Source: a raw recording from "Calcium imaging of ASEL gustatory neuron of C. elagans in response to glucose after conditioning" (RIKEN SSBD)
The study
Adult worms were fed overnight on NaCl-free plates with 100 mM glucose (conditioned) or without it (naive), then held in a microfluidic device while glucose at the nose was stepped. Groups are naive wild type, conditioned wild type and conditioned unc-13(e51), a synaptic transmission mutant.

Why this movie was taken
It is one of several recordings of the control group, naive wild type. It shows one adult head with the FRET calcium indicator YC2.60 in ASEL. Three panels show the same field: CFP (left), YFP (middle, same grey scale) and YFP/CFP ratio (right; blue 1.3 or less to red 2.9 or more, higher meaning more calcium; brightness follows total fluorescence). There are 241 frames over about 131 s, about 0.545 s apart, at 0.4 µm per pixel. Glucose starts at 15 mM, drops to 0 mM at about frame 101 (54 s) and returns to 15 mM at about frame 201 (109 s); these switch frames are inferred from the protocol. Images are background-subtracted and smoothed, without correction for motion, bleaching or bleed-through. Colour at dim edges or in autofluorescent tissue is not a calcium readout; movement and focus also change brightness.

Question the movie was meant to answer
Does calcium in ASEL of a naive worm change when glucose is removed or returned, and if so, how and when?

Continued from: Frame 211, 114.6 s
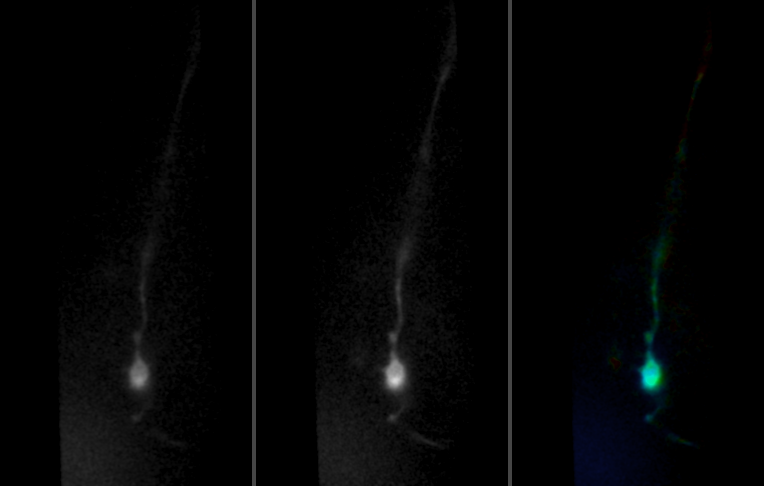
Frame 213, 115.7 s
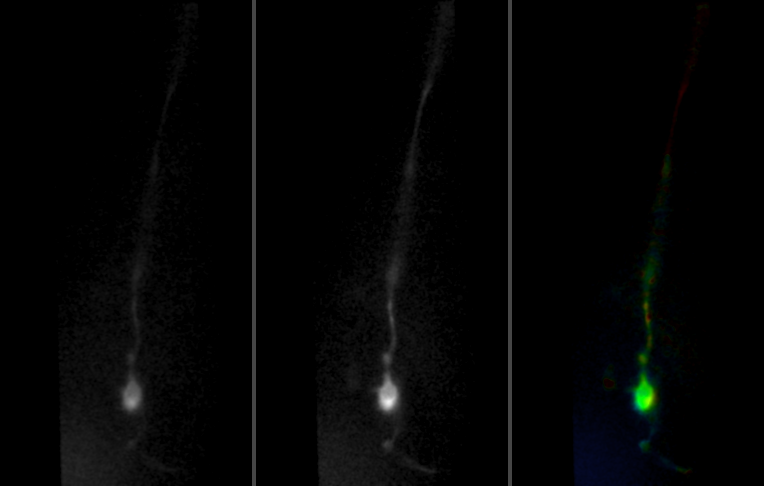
ASEL keeps loading calcium about 6 to 7 s after the inferred glucose return, turning the small rise into a clear transient. Its posterior soma climbs from about 1.8 to 2.0 and then roughly 2.15 in two half-second steps, and the presumed nuclear region follows to about 2.05. YFP brightens while CFP slips slightly, and the ratio keeps climbing as the head's backward slide slows, so movement now looks a poor explanation for the ratio itself. Voltage-gated channels are probably open, with entry outrunning the pumps.

The dendrite's basal swelling reaches about 2.3 and the proximal dendrite about 2.5, both above the soma. The presumed axonal bead reads about 1.95, but autofluorescent tissue around it lowers that value, and allowing for it the bead rises in step with the soma or slightly ahead. This gives no firm direction of spread. The climb is slower than in the earlier transients, which reached most of their height in one to two seconds; the same cell-wide pattern in constant glucose means it cannot separate a delayed ON response from another spontaneous or movement-linked event.

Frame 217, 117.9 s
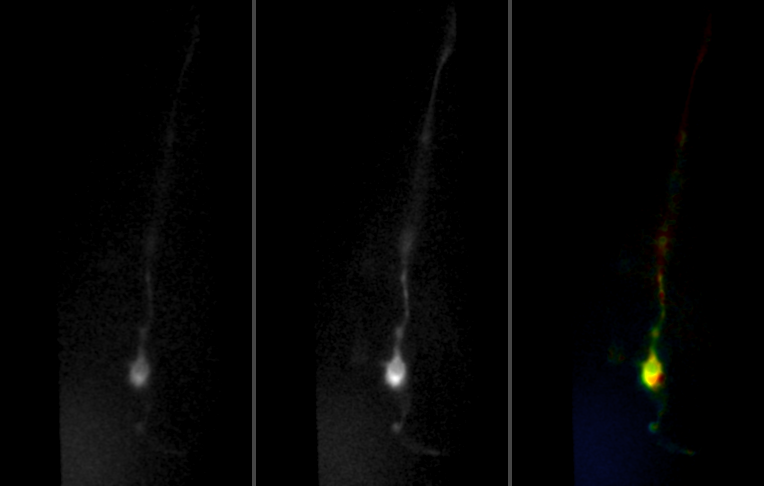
ASEL drives its calcium to a peak about 8 to 9 s after the inferred glucose return. The posterior soma climbs from about 2.15 to 2.4 by 116.3 s and 2.55 by 117.4 s, then holds, so entry and pumping are probably now nearly balanced. Somatic CFP dims while YFP brightens. The soma moves forward by about a soma length, but the rise spans both this movement and the earlier backward slide, which argues against motion as its cause. The very high ratio along one flank of the soma is probably an edge effect rather than local entry.

The basal swelling peaks near 2.9 at 117.4 s and is back near 2.5 half a second later while the soma holds. This would fit a thin region losing calcium first as drive wanes, but it is one frame during movement. The presumed axonal bead also rises, to about 2.2–2.3, so entry reaches the axon too.

This rise exceeds the removal response (about 2.2) and the 30 s transient, but falls short of those at 11.5 and 97.7 s, so its size does not identify it as an ON response.

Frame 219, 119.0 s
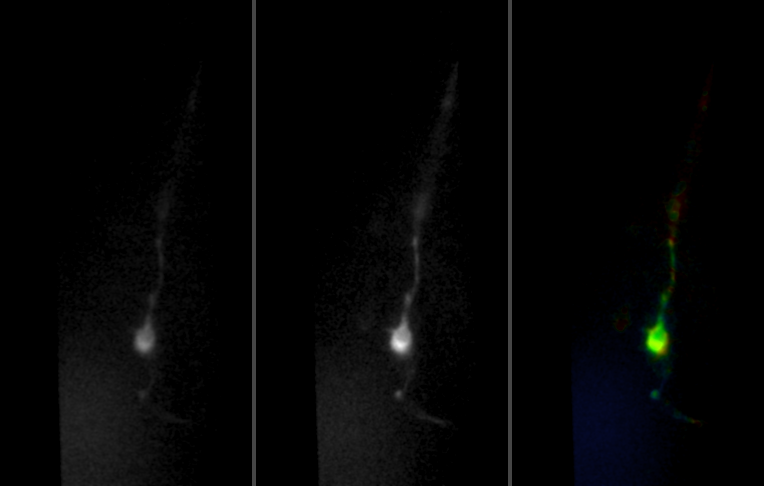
ASEL passes its peak and begins clearing calcium about 9 to 10 s after the inferred glucose return, supporting 117.4–117.9 s as the maximum. The posterior soma falls from about 2.55 to 2.4 and then 2.35 in two half-second steps, and the presumed nuclear region drops to about 2.15. The dendrite's basal swelling falls to about 2.3 and the axonal bead slips too, so pumps now probably outpace entry throughout the cell.

The head carries the soma forward by about one and a half soma lengths, and the anterior dendrite slides back out of the imaged strip. Somatic CFP brightens only slightly as YFP dims, so focus may exaggerate the fall. The very high flank signal largely disappears, supporting an edge effect.

Glucose should remain present, so any ON response here is probably brief rather than sustained; a spontaneous transient would look much the same.

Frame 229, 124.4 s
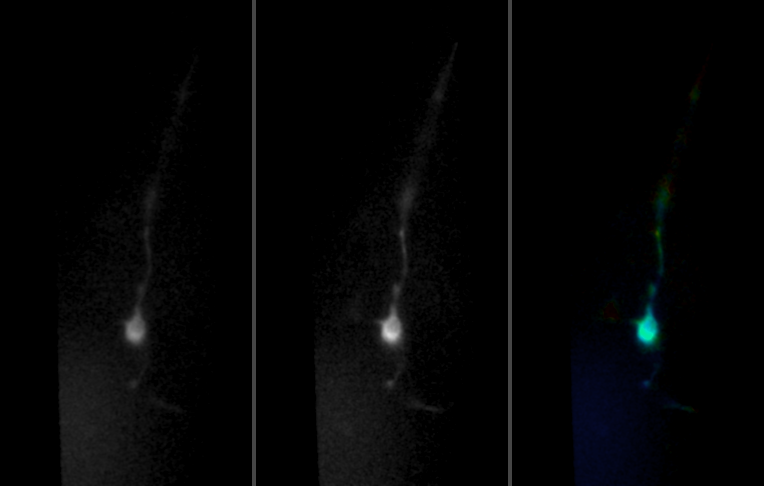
ASEL keeps clearing calcium between about 10 and 15 s after the inferred glucose return, with no sustained ON phase. Its posterior soma falls from about 2.35 to 2.1 by 120.6 s, 1.9 by 122.8 s and 1.8 by 124.4 s, while the presumed nuclear region ends near 1.7–1.8. Somatic YFP dims while CFP brightens slightly. The ratio falls smoothly after the head has nearly stopped moving, so focus is now a less likely explanation for the decline that began by 119.0 s.

The basal swelling and presumed axonal bead fall too, so pumps and stores are probably outpacing entry cell-wide. The mid-dendrite still reads above the soma, but it is dim.

A fall from 2.2 to about 1.8 took over 20 s after removal, but only about 5 s here, close to the decay after the second transient and a little faster than after the 97 s one. This leaves the slow post-removal tail as the unusual feature, consistent with lingering entry then. The return transient remains indistinguishable from a spontaneous one.

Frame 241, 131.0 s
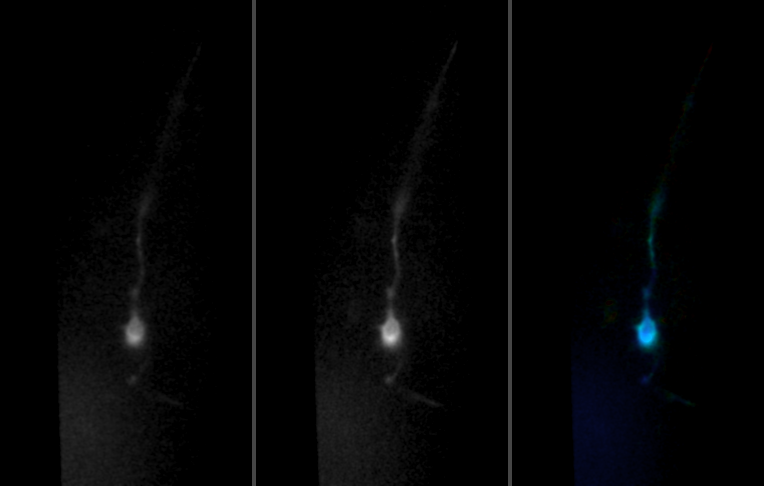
ASEL returns its calcium almost to rest by about 22 s after the inferred glucose return, with no further transient before the recording ends. Its posterior soma falls from about 1.8 to 1.6, slowing along the way, while the presumed nuclear region reaches about 1.55. The dendritic base, mid-dendrite and presumed axonal bead drift lower too. The head barely moves, so this is probably cell-wide clearance that weakens as calcium nears rest. Summed fluorescence is no lower than at the start, so bleaching probably contributes little. Steady 15 mM glucose therefore does not hold ASEL's calcium high.

Overall, ASEL produced five clear transients, two of them soon after glucose steps: within about half a second of removal and about 5 s after return. The other three, including the two largest, came in nominally constant glucose. The removal rise stands out by lasting far longer, and ASEL in three other naive worms rises at the same moment, so an OFF response is well supported. None of those worms shows a matching rise 5 s after return, so the late transient here is probably spontaneous or linked to the head pull. One unc-13 worm, conditioned with glucose, also shows large swings in constant glucose, so synaptic vesicle release is probably not essential for such activity.

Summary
ASEL is a taste neuron that carries signals from its nose-tip cilium through the dendrite to axonal synapses. Depolarisation probably opens voltage-gated calcium channels, and pumps and stores then clear the load. In salt sensing, L-type EGL-19 channels carry the signal from cilium to soma (PMC6401061). YC2.60 reports calcium as opposite CFP and YFP changes.

In constant 15 mM glucose, ASEL cleared an initial load by about 6 s, then fired transients peaking at 11.5 s and about 30 s before settling at a ratio of about 1.55 by 53.5 s. At the inferred removal (54 s) calcium rose from 55.1 s, reached 2.2 by 57 s, held for about 5 s, then declined slowly and unevenly, with a small rebound at 71–73 s, to about 1.7 by 91.7 s. With glucose absent, the largest transient began near 96 s and peaked off the displayed scale at 97.7 s. After the inferred return (109 s), calcium fell first, rose from about 114 s, peaked near 2.5 at 117.4–117.9 s and was almost at rest by 131.0 s. Head movements alone did not explain the main transients.

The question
Largely answered for removal, not for return. Calcium rose within about half a second of the inferred removal. In this worm alone that could be coincidence, since three comparable or larger transients (11.5, 30 and 97.7 s) came in nominally constant glucose. However, ASEL in three other naive worms also rose within about a second of the same moment, and 15 s after onset about 60% of this rise remained, where each of those three transients was fully cleared. An OFF response to removal is therefore well supported; a flow artefact at the switch is not excluded. One glucose-conditioned wild-type worm rose then too, so conditioning is not needed for the response and does not abolish it; its effect on size cannot be judged from so few animals. Return brought no immediate rise here (109.2–113.5 s). The transient from about 114 s has no counterpart in the other naive worms and is probably not an ON response; calcium falling after return is the more common pattern. Switch times are inferred.

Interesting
1. ASEL fires large, irregular transients without a nominal glucose change. I am confident they are calcium signals, not of their cause: intrinsic excitability, network input, flow or excitation light. One conditioned *unc-13* (synaptic vesicle release) worm also shows large swings in constant glucose, so fast synaptic input is probably not essential. Test with no-switch recordings, a flow dye, varied light dose, naive *unc-13* and *unc-31* (dense-core vesicle release) mutants.

2. Calcium took about 25 s to fall from 2.2 to 1.75 after removal, but 5 to 8 s after the other transients. Lingering entry could explain this better than tired pumps, since recovery from 97.7 s was fast. Confidence is moderate: the rebound and movement complicate the comparison. Test with repeated removals at varied times and in *tax-4* mutants.

3. The three largest backward head pulls (about 6, 69 and 113 s) were each followed within about one to three seconds by a calcium rise, but the rises at 28, 55 and 96 s came without one. Motor-linked input or nose deformation may add to ASEL activity. Confidence is low with three events. Test by scoring head movement across all worms and in immobilised animals.

4. The dendrite and its base usually rose before the soma, but the axonal bead often did too once surrounding autofluorescence is allowed for. Fast loading of thin processes is therefore as good an explanation as sensory-side drive. Confidence is low. Test with faster, motion-corrected volumetric imaging and cilium-defective mutants.

